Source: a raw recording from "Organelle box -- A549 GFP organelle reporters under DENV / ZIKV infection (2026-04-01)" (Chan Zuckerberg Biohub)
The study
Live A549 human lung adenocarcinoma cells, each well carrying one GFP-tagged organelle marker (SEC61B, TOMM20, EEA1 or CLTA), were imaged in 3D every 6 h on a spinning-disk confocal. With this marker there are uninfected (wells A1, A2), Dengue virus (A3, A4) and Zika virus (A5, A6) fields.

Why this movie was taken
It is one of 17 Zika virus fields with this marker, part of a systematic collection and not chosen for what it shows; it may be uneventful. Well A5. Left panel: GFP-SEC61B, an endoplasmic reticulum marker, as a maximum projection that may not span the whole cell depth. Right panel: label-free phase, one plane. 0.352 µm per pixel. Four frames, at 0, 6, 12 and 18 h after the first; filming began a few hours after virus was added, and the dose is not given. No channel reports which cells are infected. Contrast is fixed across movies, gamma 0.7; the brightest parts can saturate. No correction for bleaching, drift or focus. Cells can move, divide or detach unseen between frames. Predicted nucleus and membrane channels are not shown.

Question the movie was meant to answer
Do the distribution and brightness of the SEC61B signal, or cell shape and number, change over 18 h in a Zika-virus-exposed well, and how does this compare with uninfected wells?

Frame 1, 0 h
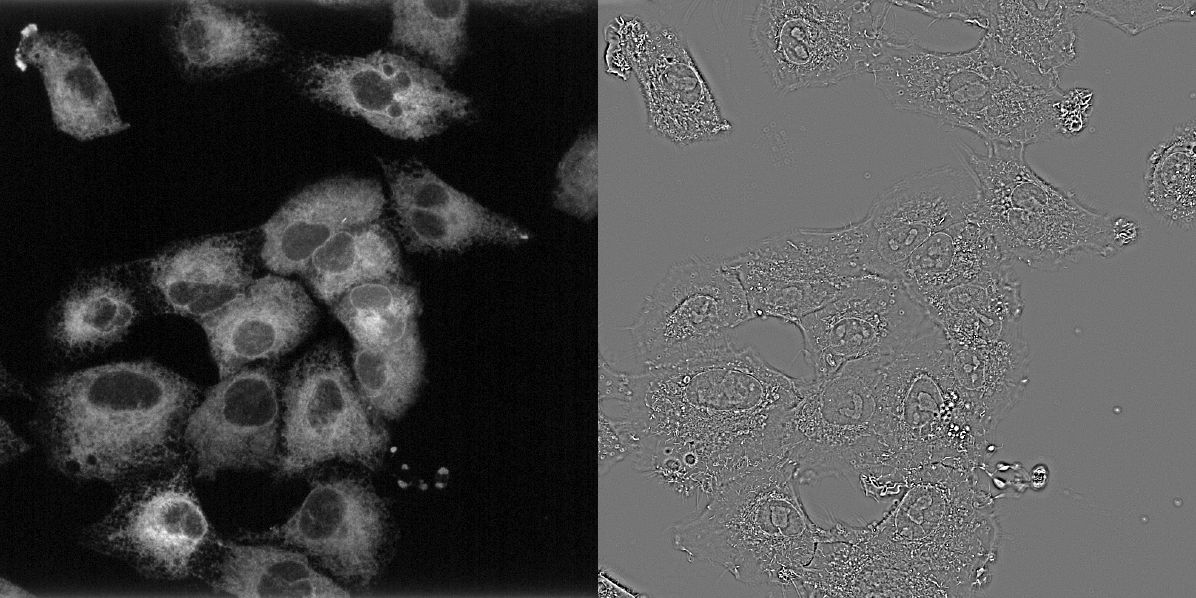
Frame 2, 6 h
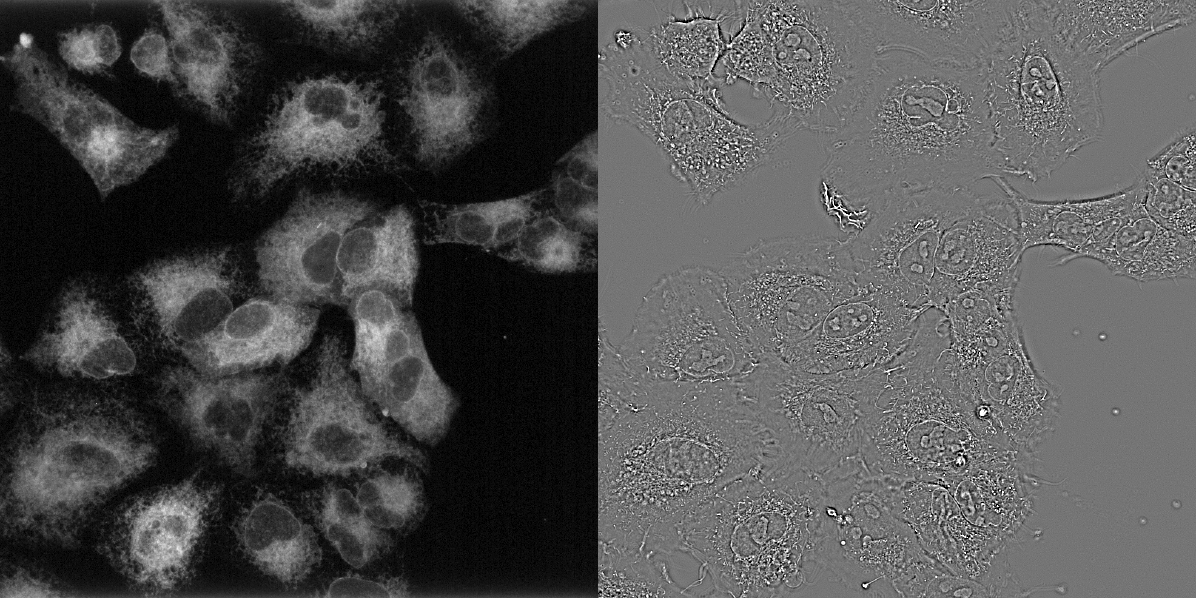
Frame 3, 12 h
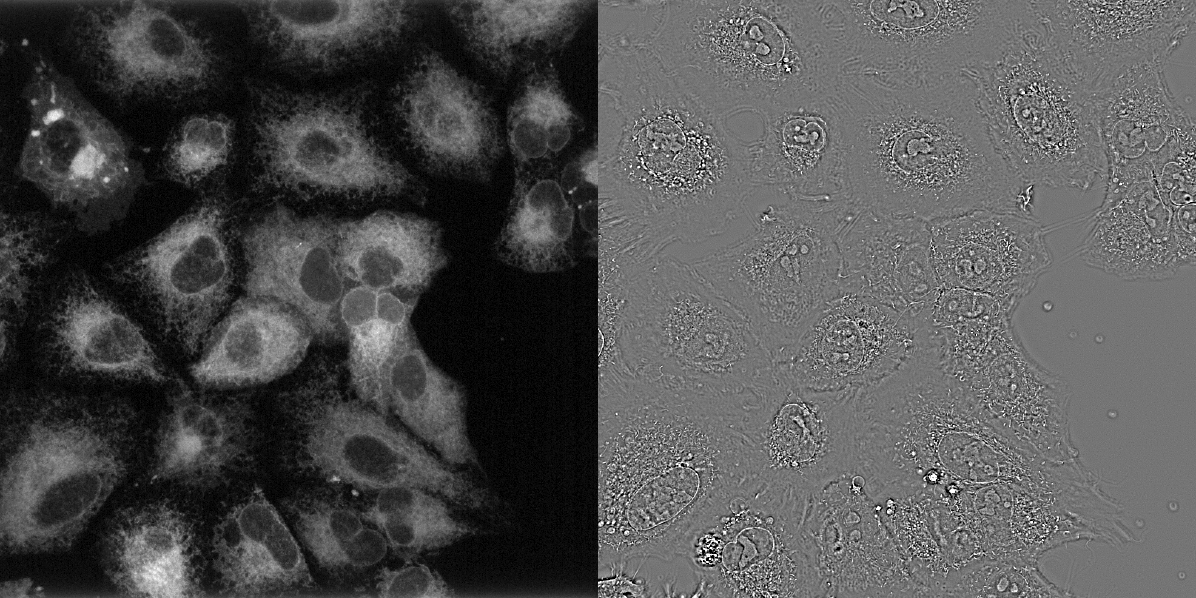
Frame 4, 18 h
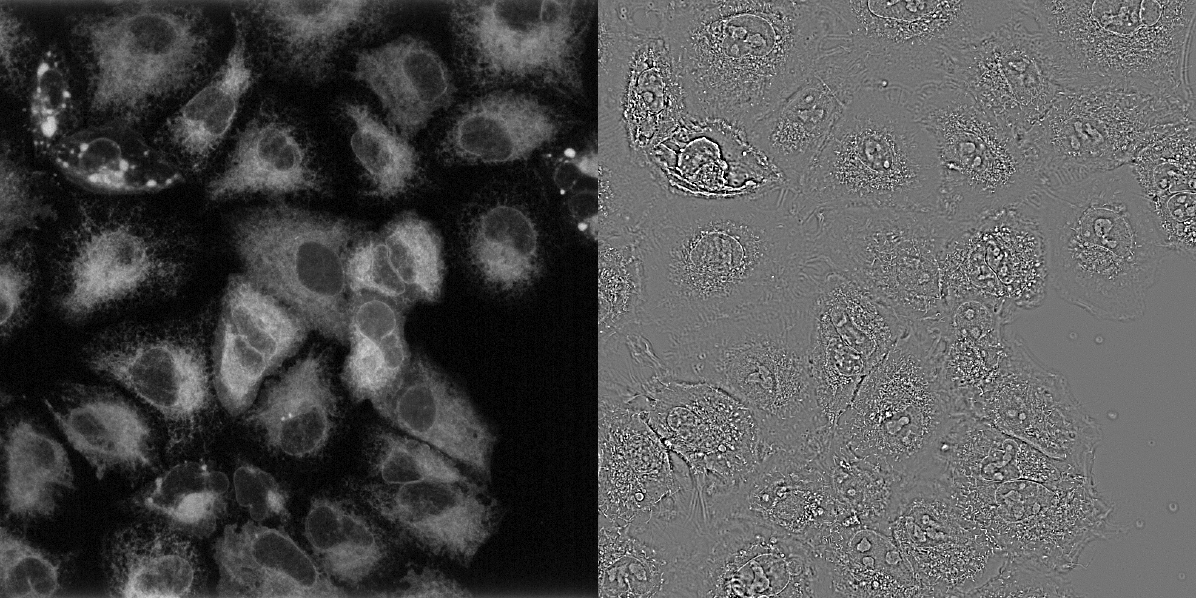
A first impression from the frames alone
A smooth, dim SEC61B haze fills the altered cell's lamella where its neighbours show a tubular mesh. At 12 h the flat margin of this cell carries a weak, nearly textureless signal out to its edge, while nearby healthy cells have open tubules ending in dark gaps. Loss of peripheral ER alone should leave the margin dark. The haze could be GFP marker in the cytosol, either not inserted (SEC61B is tail-anchored) or cleaved from its anchor, or ER broken into vesicles below resolution, or thin sheets. Soluble marker would mean that total GFP no longer reports ER membrane, which weakens the packed-membrane reading. The cause is a guess.

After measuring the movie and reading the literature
Dim, smooth ER-marker glow in one cell's edge
In one cell from a Zika-exposed well the thin outer rim glowed weakly and evenly where neighbouring cells show a net of endoplasmic reticulum tubules, but smooth dim glow also occurs in uninfected wells and its cause cannot be told from these pictures.

First, what could not be tested: whether this marker is soluble, on ER membrane or on the plasma membrane, and whether the cell is infected. Only one cell shows it, in 1 of 6 movies.

The endoplasmic reticulum (ER) of a spread A549 cell normally thins towards the rim into tubules with dark gaps. At 12 h one upper-left cell with bright SEC61B masses instead carries a weak, even signal in its lower lamella, ending at a sharp lobed edge. This is real: mean 11-12 against a void of 2-3, with correlated texture 0.12-0.14 of the mean, against 0.36-0.54 in 4 of 4 neighbour lamellae and 0.31-0.48 in 3 of 3 uninfected meshes. Its right and upper flanks are less clean. A similar patch at 6 h is probable: two measures support it, one does not. By 18 h the rim has gone.

Could the processing make it? Maximum projection and down-sizing can merge a dense ER into a smooth glow, and the raw stack is not available. But the same processing leaves mesh visible in neighbours at similar brightness, and the edge is sharp. My blur test is weak, because a brightness gradient limits it.

What is the signal? Freed GFP should fill the thick nucleus. Dim parts of this nucleus (8-10) are no brighter than the thin lamella, and its mean is below three neighbours'. Against that, its mean (16.6) is above the lamella, it was 33 at 6 h, and dim parts may be nucleoli. So cleavage is less likely but not excluded, and chaperone-held full-length marker is untested. I favour unresolved membrane-bound marker at only about 40% (inference).

Nothing ties it to Zika. Smooth dim GFP appears in 2 of 2 uninfected movies: a diffuse cell with filled nucleus and a dim cell with dark nucleus, plus a 90-px smooth margin patch. The combination with bright masses was clearly matched in 0 of 5 other movies.

There is no source paper. The nearest result I opened is peripheral ER loss with vesiculation in dying A549 cells (PMC11938384); perinuclear ER concentration in Zika infection is also published. What is left as new is one hazy lamella of unknown cause. The caution stands in weak form: in this cell, total GFP includes signal not in resolved ER.

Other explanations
(1) Uninserted, chaperone-held full-length GFP-SEC61B outside the nucleus, about 20%. For: SEC61B insertion depends partly on EMC and TRC40 (PMC5788257). Against: nothing direct; no test here separates it. (2) Freed GFP from cleavage, about 10%. For: nuclear mean exceeds the lamella. Against: dim nuclear parts; no SEC61B hit among NS2B3 substrates in PMC13392929 (word search). (3) Baseline diffuse GFP or autofluorescence of that cell, unrelated to virus, about 26%. For: a diffuse uninfected cell at about 21, nucleus 17 (one cell measured), and a smooth dim cell with dark nucleus in the other uninfected well (20.1 vs 6.7). Against: 5th percentiles in four neighbour lamellae are only 1.8-4.5. (4) Defocus, projection, down-sizing or display, about 4%: see full report.

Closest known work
All were opened only as passages around search words. Nearest: PMC11938384, A549 cells treated with alpha1-oleate lose peripheral ER, vesiculate and gather ER at the nucleus. Same: cell line, perinuclear ER gathering in a stressed cell; differs: no virus, ER-Tracker, periphery becomes depleted rather than hazy. PMC10754076: Zika RCs from peripheral and perinuclear ER converge and take about half the ER; no lamellar haze in the passages read. PMC7708840: Sec61b-GFP in Zika-infected U87 by STED, dense central tubular matrix; cites peripheral 'sheets' being dense tubular matrices. PMC5788257: Sec61b insertion partly needs EMC and TRC40. PMC9640912: engineered dengue-protease-released reporter, not SEC61B. PMC13392929: NS2B3 substrates, FAM134B listed. Left as new: only the smooth lamellar haze itself, in one cell.

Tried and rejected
A first automatic detector missed even the 12 h haze, so its zeros are discarded. A looser one found it (lower lobe 1,595 px) but marked rims in every condition; used only for candidates. The local-CV scan found the 12 h haze, missed the 6 h patch, and elsewhere is dominated by dim or diffuse cells, with small clusters in other cells too (75 and 76 px in the main movie at 18 h; 88 px in uninfected2_4 at 12 h); no infected-versus-control rate is claimed. The blur test is weak: blurred neighbour mesh levels off at CV 0.38, partly from its brightness gradient, so it does not by itself exclude defocus. Boxes that crossed edges are not used (uninfected1_7 f1 margin, uninfected2_4 f1 margin, main f4 neighbour haze; a check: ZIKV2_5 f4 cytoplasm). A fourth neighbour nucleus box was probably misplaced.

